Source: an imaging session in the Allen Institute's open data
# Visual cortex identifies the familiar pictures that the mouse misses

A mouse trained to report changes of picture was shown six pictures it had never seen, mixed with two it already knew. Practice might have favoured the old pair, but while it worked the mouse caught 94% of changes to a new picture and only 38% of changes to an old one. Its visual cortex had not lost the old pictures. On all 18 of those missed changes to an old picture, the excitatory cells showed which one had arrived within about a fifth of a second. What they did not produce was a large surge of total activity, and the mouse behaved much as if it were waiting for that surge.

After 26 minutes the mouse stopped working, while its cortex went on signalling changes. The idle remainder of the session exposed something else: activity in one visual area, AM, climbed steeply about half a second before the mouse began to run.

## The circuit and the task

Primary visual cortex (V1) passes signals to a ring of higher visual areas. The lateromedial (LM) and anterolateral (AL) areas lie at its outer edge. The anteromedial area (AM) lies on the inner side, bordering parietal cortex, where vision meets movement. Excitatory neurons carry most of the traffic among these areas.

In this five-month-old female mouse, excitatory neurons made the calcium indicator GCaMP6f. Five fields were imaged together, about 11 times a second. Two lay in V1, at depths of 175 µm (98 cells) and 271 µm (137 cells). The others lay in LM (128 cells), AL (134) and AM (117), at 271 to 300 µm, so one field stands for each higher area. That makes 614 cells once duplicates are removed.

Two signals matter here. An event is a calcium transient in one cell, probably a short burst of spikes, and a cell counts as active on a flash if it had an event within half a second. The neuropil is the mesh of axons and dendrites between cell bodies. Its brightening gives a rough sum of local excitatory activity, and it began about 50 ms after each picture appeared.

A picture flashed for a quarter of a second every three quarters of a second, repeating until another took its turn. Licking at the change earned water, and licking early postponed the change. A few repeats (151 in the hour) were skipped. The mouse could run on a wheel. Five minutes of blank grey screen came before and after the task, and a five-minute film ended the session. All measurements below come from this one session, and work by others is marked as such.

## Old pictures recruit half as many cells

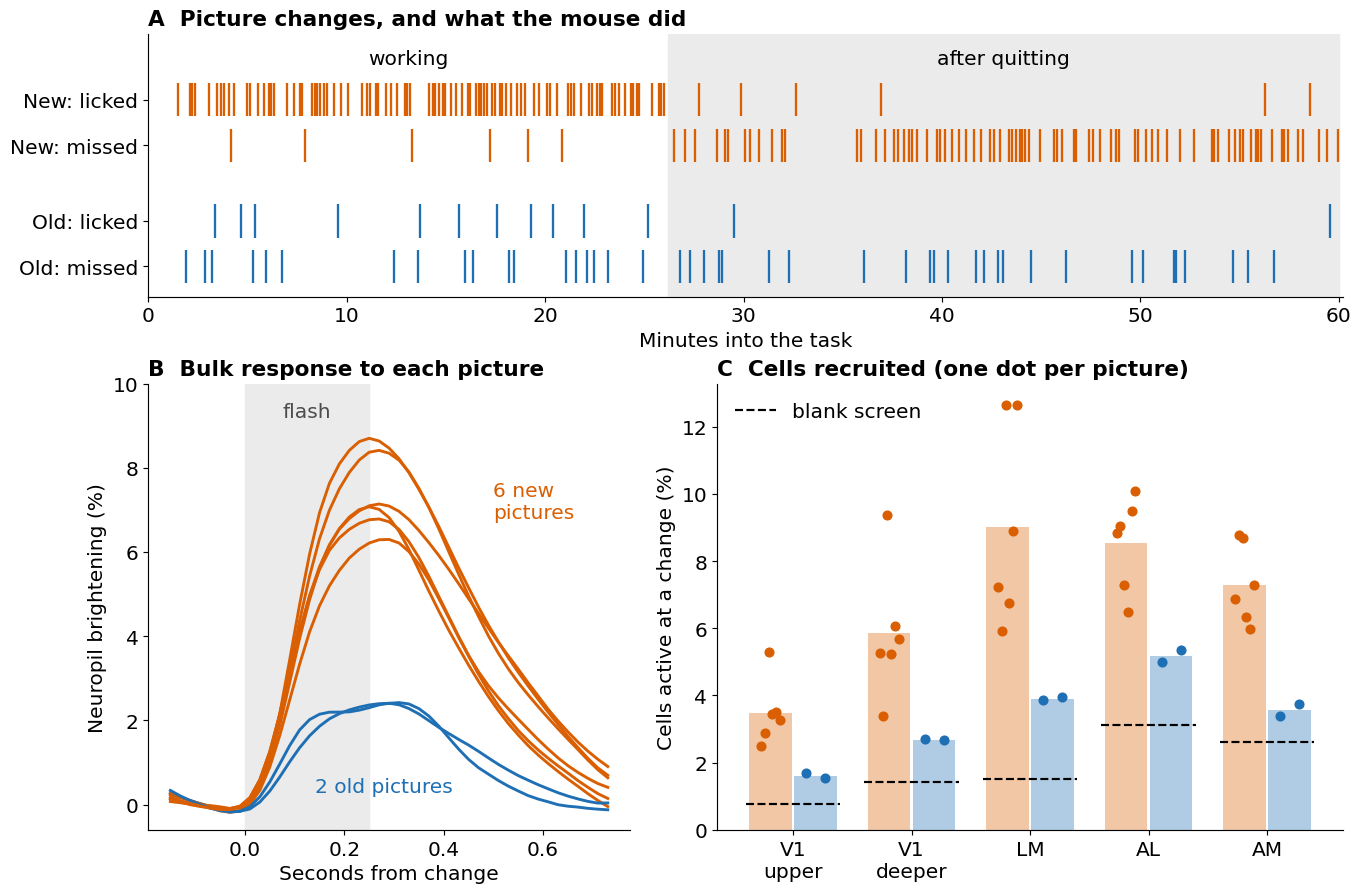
While it was working, the mouse licked at 92 of 98 changes to a new picture, with a median delay of 0.28 s. It caught 9 of 15 changes to one old picture and just 2 of 14 to the other. The failure depended on direction. Leaving an old picture for a new one was detected 25 times out of 25, but the reverse only 7 times out of 24. Changes between the two old pictures were caught 4 times out of 5.

The cortex showed the same imbalance. Over the whole hour, a change to a new picture activated 7.0% of the cells and a change to an old one 3.5%, against 1.9% in an equal stretch of blank screen. The neuropil brightened by 6.3% for new pictures and 2.2% for old. On both measures, the two old pictures were the weakest of the eight in all five fields. The gap was already fully formed in upper V1, at 3.5% of cells against 1.6%, so it is not something that appears only in higher areas.

Licking and reward do not explain it. Later, when the mouse sat still and did not lick, new pictures activated 5.1% of cells and old ones 1.7%. A somewhat smaller gap survived among large events that stood well clear of the neuropil. Weighting events by size reversed it in upper V1 during work, but only through one strongly responding cell. The main doubt is that there were only two old pictures, which might simply be weak stimuli. Any given pair has a 1 in 28 chance of ranking last.

Other work makes familiarity the likelier cause. In this task, long experience with pictures lowers excitatory activity. New pictures also drive VIP interneurons, which can release excitatory cells from inhibition, whereas familiar pictures suppress them (Garrett et al., 2020, eLife). In V1, familiar gratings recruit inhibitory somatostatin cells (Hayden et al., 2021, Journal of Neuroscience). Stronger inhibition for well-known pictures is therefore a plausible mechanism, though no inhibitory cells were recorded here.

## A few cells are enough to identify a missed picture

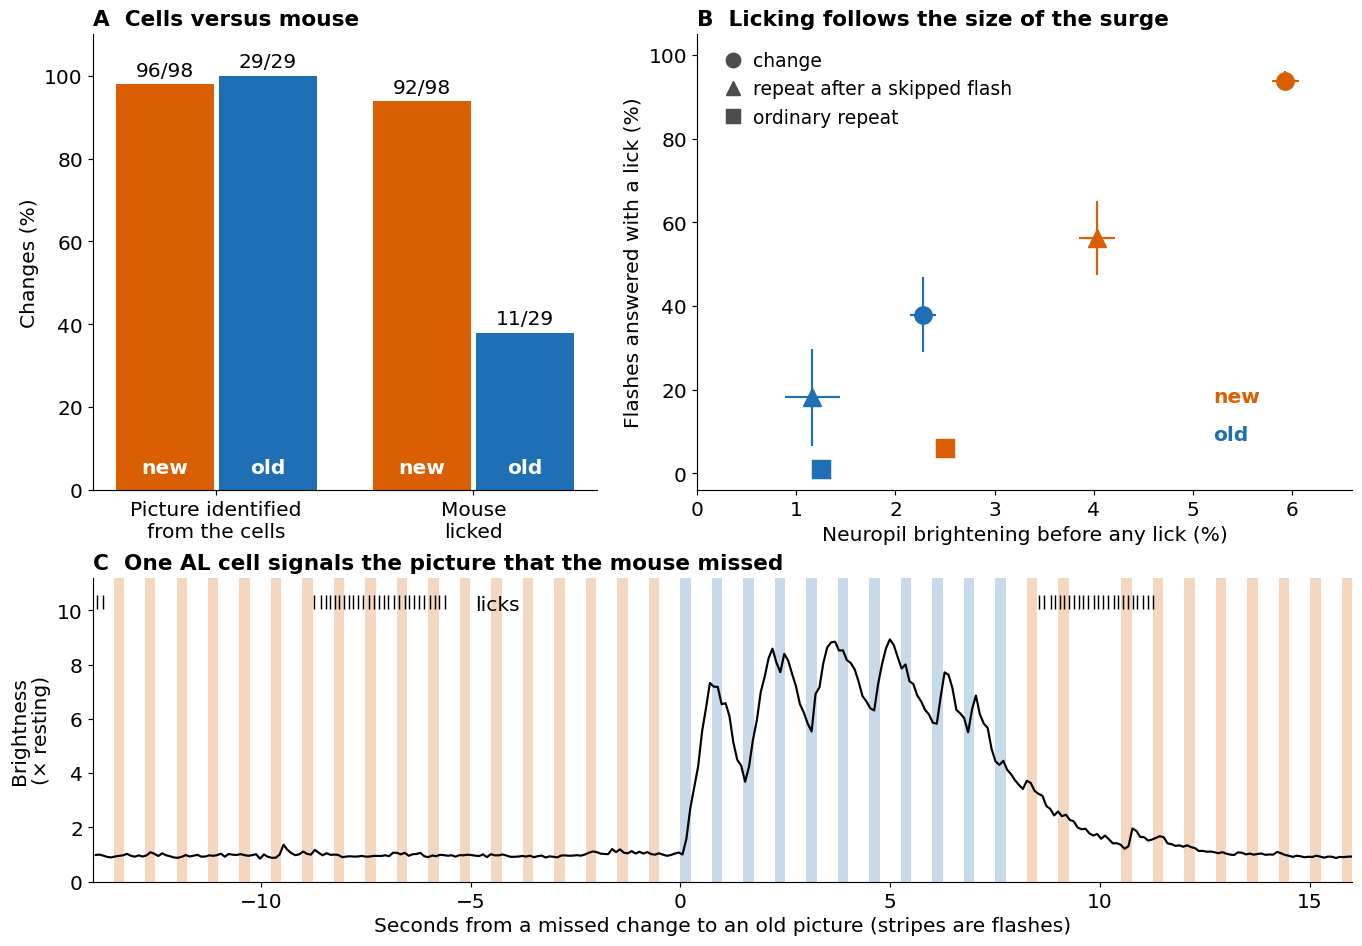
The pattern across all the cells in the first 0.22 s of a flash, before the lick, identified the picture on 91% of all flashes. This readout was tested on trials it had not been trained on, and chance was one in eight. It was right on all 29 changes to an old picture during the working period, including the 18 that the mouse missed. The ten most informative cells alone identified 15 of those 18, whereas ten taken at random managed about 3.

Repeats of an old picture are the extreme case. They activated 1.9% of the cells, the same fraction as a blank screen, yet they were identified 94% of the time. An old picture changed which cells fired while hardly changing how many.

The code was sparse. The median cell had about two events a minute, and the busiest tenth of the cells produced 35% of all events. Of the 614 cells, 355 had a picture preference that held up on separate trials. The typical one answered only 11% of flashes of its favourite, against 1.7% of other flashes. Just 37 of these cells favoured an old picture, where an even share would be 89. The shortfall lay among the occasional responders. Each old picture had about 9 cells that answered more than a fifth of its flashes, close to the 11 for a new picture, but only about 10 less dependable cells against 43.

One AL cell stood out. It gave 78% of its event activity to the old picture that the mouse nearly always missed, although that picture filled only 11% of the task. The cell at least doubled its brightness within three seconds on 10 of that picture's 12 misses during the working period. Sometimes it reached nine times its resting level and stayed bright across flashes and gaps until the picture was replaced. One LM cell behaved similarly for a new picture, on 28 of its 31 turns. Repetition did not weaken either cell over the first several flashes.

A reasonable guess is that experience prunes the weak, occasional responders and spares a dependable core. That would preserve a picture's identity while reducing its total drive. Proving it would require following the same cells through learning.

## Licking roughly follows the size of the surge

Repetition quickly quietens the population. After the mouse had quit, so that drinking hardly interfered, a new picture activated 5.9% of cells on its first flash and 3.0% on its second, and then stayed near that level. Activity probably jumps at a change because the incoming picture reaches cells and synapses that have not just been used. A downstream circuit could solve the task by detecting that jump without ever comparing two pictures.

Such a detector should be fooled by a pause that lets the circuit recover. After a skipped flash, the same new picture activated 4.6% of cells in LM, AL and AM, up from 3.1% just before. V1 cell bodies barely rebounded (2.9% from 2.7%), although the V1 neuropil did. The higher areas rebounded even when no lick followed.

The mouse was indeed fooled. It licked at 18 of 32 such returns of a new picture (56%), compared with 6% of ordinary repeats. An unchanged new picture after a pause thus drew licks at least as often as a real change to an old one. The cells identified the unchanged picture correctly on every one of these mistakes. Old pictures rebounded less and drew 2 licks in 11 returns. The empty slot itself drew none in 37.

Early neuropil brightening followed the same order as the licks. It was 5.9% for a change to a new picture, 4.0% for a new picture returning after a pause (partly because it started from a dimmer level), and 2.3% for a change to an old one. Across the working period, this one number ranked a licked flash above an ignored one 85% of the time. A published network model with depressing synapses likewise produces direction-dependent errors and licks after skipped flashes (Hu et al., 2021, PLoS Computational Biology).

The fit has two limits. Ordinary repeats of new pictures brightened the neuropil by 2.5%, as much as changes to old ones, yet drew licks 6% of the time rather than 38%. Cell bodies did tell the two apart: before the lick, the repeats activated 1.6% of cells and the changes 2.2%. The neuropil alone therefore cannot explain the licks, though the number of cells firing comes closer. And for a given picture and kind of flash, the surge predicted licks poorly: 65% for changes and 60% or less for repeats, where chance is 50%. The surge explains which situations are hard much better than it explains single decisions.

## The first sight of a new picture doubles the response

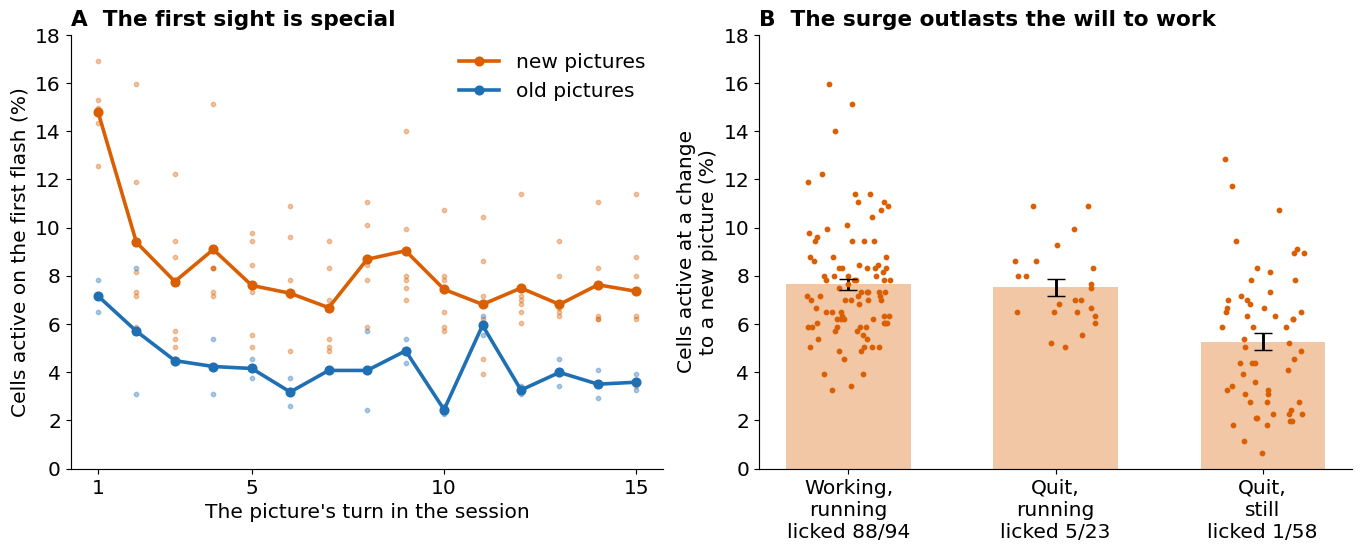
The very first flash of each new picture activated 14.8% of the cells, with a range of 12.5% to 16.9% across the six. At the start of the picture's second turn the figure was 9.4%, and from the third it was close to 8%. For five of the six, that first flash was the strongest of their first 28 turns.

Five of these first sights fell in roughly the first two minutes, but excitement at the start of the task is not a sufficient explanation. One picture did not appear until five and a half minutes in. It still activated 15.0% of cells, against 6.9% on its later turns in the working period.

The old pictures also started high, at 7.2% against 4.2% later. But both first appeared in the opening 70 seconds, with free water and a widened pupil, and one did better still on its second turn in that same stretch. Their bonus could reflect either the first encounter of the day or early arousal.

Absence restored only a little of the first-sight response. With the mouse running, a new picture that returned within 30 seconds activated 6.3% of cells. After a longer absence it activated about 8%, with no further gain out to three minutes or so. Nor did an hour make new pictures old. After hundreds of flashes each, they still recruited more than twice as many cells as the old pair in the later part of the session (5.9% against 2.5%).

The circuit thus appears to hold several memories at once. One builds in a single flash and fades over seconds to tens of seconds, as synaptic depression would. Another is laid down in a picture's first turn and lasts the session. A third, if familiarity is indeed what separates old from new, needs more than one session's exposure. The last two probably involve longer-lasting synaptic change, but this recording cannot locate it.

## The surge continues after the mouse quits

The mouse caught all 20 changes to new pictures in its last five working minutes. Then, having earned about 0.75 ml of water, it stopped, and scored on only 6 of the remaining 87. The spout still registered contacts, mostly during fast running, but they bore no relation to the timing of the flashes. Drowsiness is unlikely, since the pupil was about 16% wider than before and the mouse kept running in bouts.

Cortical responses did fall after quitting, which might suggest a loss of attention. But most late changes arrived while the mouse was still, partly because contacts during running postponed them. When it was running, a change to a new picture activated 7.5% of cells, against 7.6% during work with first sights excluded. Early neuropil brightening was also unchanged, at 6.2% against 5.9%. This comparison rests on 23 late changes, and it held for the 18 with no spout contact.

Stillness lowered recruitment to 5.3%. The drop was largest in AM, from 8.4% to 4.8%, nearly as large in LM, and slight in upper V1. Running is well known to boost visual responses in mice, and here it accounted for most of the overall fall in the surge to new pictures. It did not account for everything. Even during running, AL's response to new pictures slipped from 9.8% to 8.1% of cells, and 14 late changes to old pictures activated 3.1% of all cells, down from 4.2%. Still, the surge to new pictures was largely intact. My guess is that quitting happened downstream, in circuits that weigh that signal against thirst.

## Cells that answer a missing flash mostly prefer a blank screen

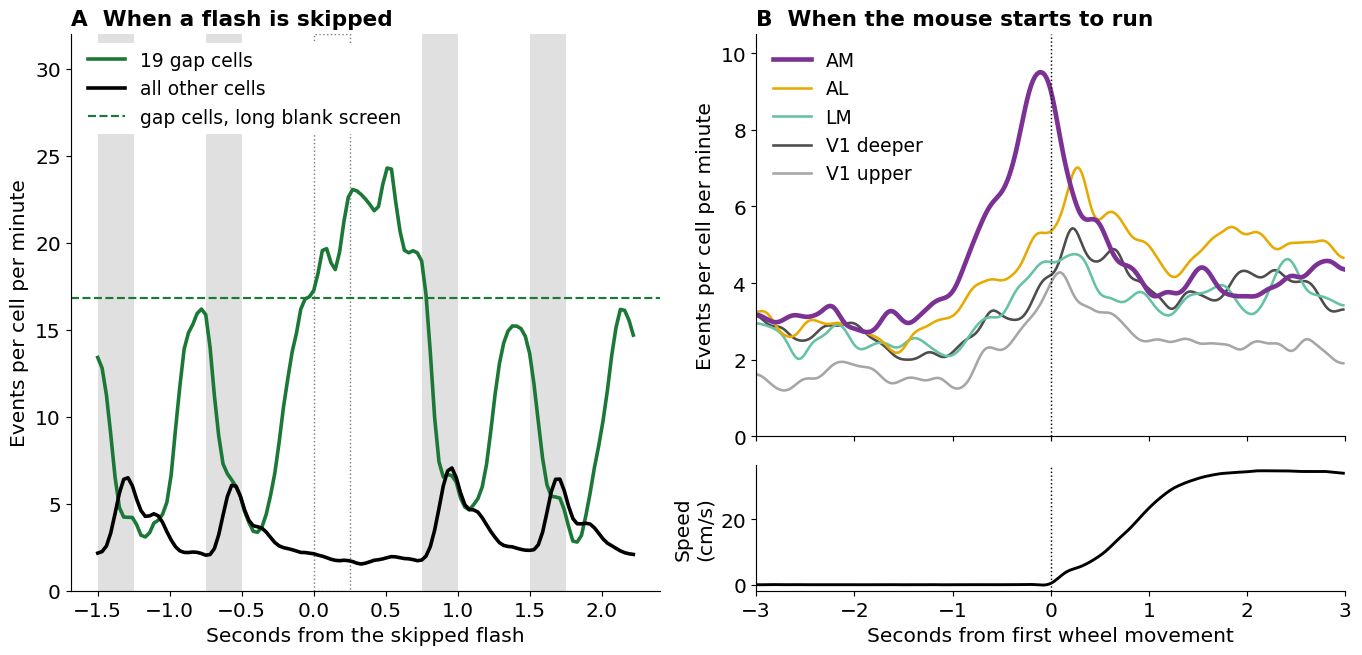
Most cells fell quiet when a flash was skipped, but 19 became more active. Fourteen of these gap cells lay in AL and AM, and only three among the 235 cells of V1. Their rate rose from about 9 events a minute in an ordinary flash cycle to 21 during the omission, a rise that held on separate trials.

They look like detectors of a broken expectation, but their behaviour at other times suggests something simpler. During the long blank screens, when no flash was due, they averaged 17 events a minute, seven times the rate of other cells. Each flash pushed them down, and they recovered in each gap. A skipped flash let the recovery run on, with a modest overshoot. Release from picture-driven inhibition would explain most of this. One LM cell is a real exception, with 24 events a minute during omissions and only one a minute on the long blank screen.

## AM fires before the mouse runs

The mouse started running from at least three seconds of rest 86 times, nearly always after quitting the task. AM cells anticipated these starts. Their rate rose from 3.1 events a minute at rest to 7.7 between 0.6 and 0.1 s before the wheel moved. The rise was half complete about 0.5 s before movement and peaked 0.1 s before it. Once the mouse was at speed, the rate had fallen back to about 4. Eighteen of the 117 AM cells showed the effect individually.

The other fields also stirred early, but gained only 0.6 to 1.8 events a minute, against 4.6 in AM. They peaked 0.1 to 0.3 s after movement began. AM's burst remained when the average response to the pictures was removed, and it was present among large events alone. It was similar in size on the blank screen, though 12 starts there are too few to be sure. It was clear in event counts and in the neuropil, but marginal in average cell brightness once all shared background was stripped out.

The burst is not specific to running. A rapid eye movement accompanied 70 of the 86 starts. AM's rise was just as large when the eyes stayed still until the last tenth of a second, so a shifting retinal image is an unlikely cause. But AM activity also doubled ahead of 25 eye movements made at rest. It did not build up ahead of 55 smaller ones made in mid-run, and peaked only after them. No comparable build-up preceded mistaken licks.

My guess is that AM receives advance notice when a resting mouse is about to move, perhaps from frontal cortex or the thalamus. Small shifts of posture that the wheel cannot register could also contribute, and the brain did move slightly more just before starts. Either way, the AM population was driven by two quite different things in this mouse: the arrival of a new picture, and the moment before the animal set off.

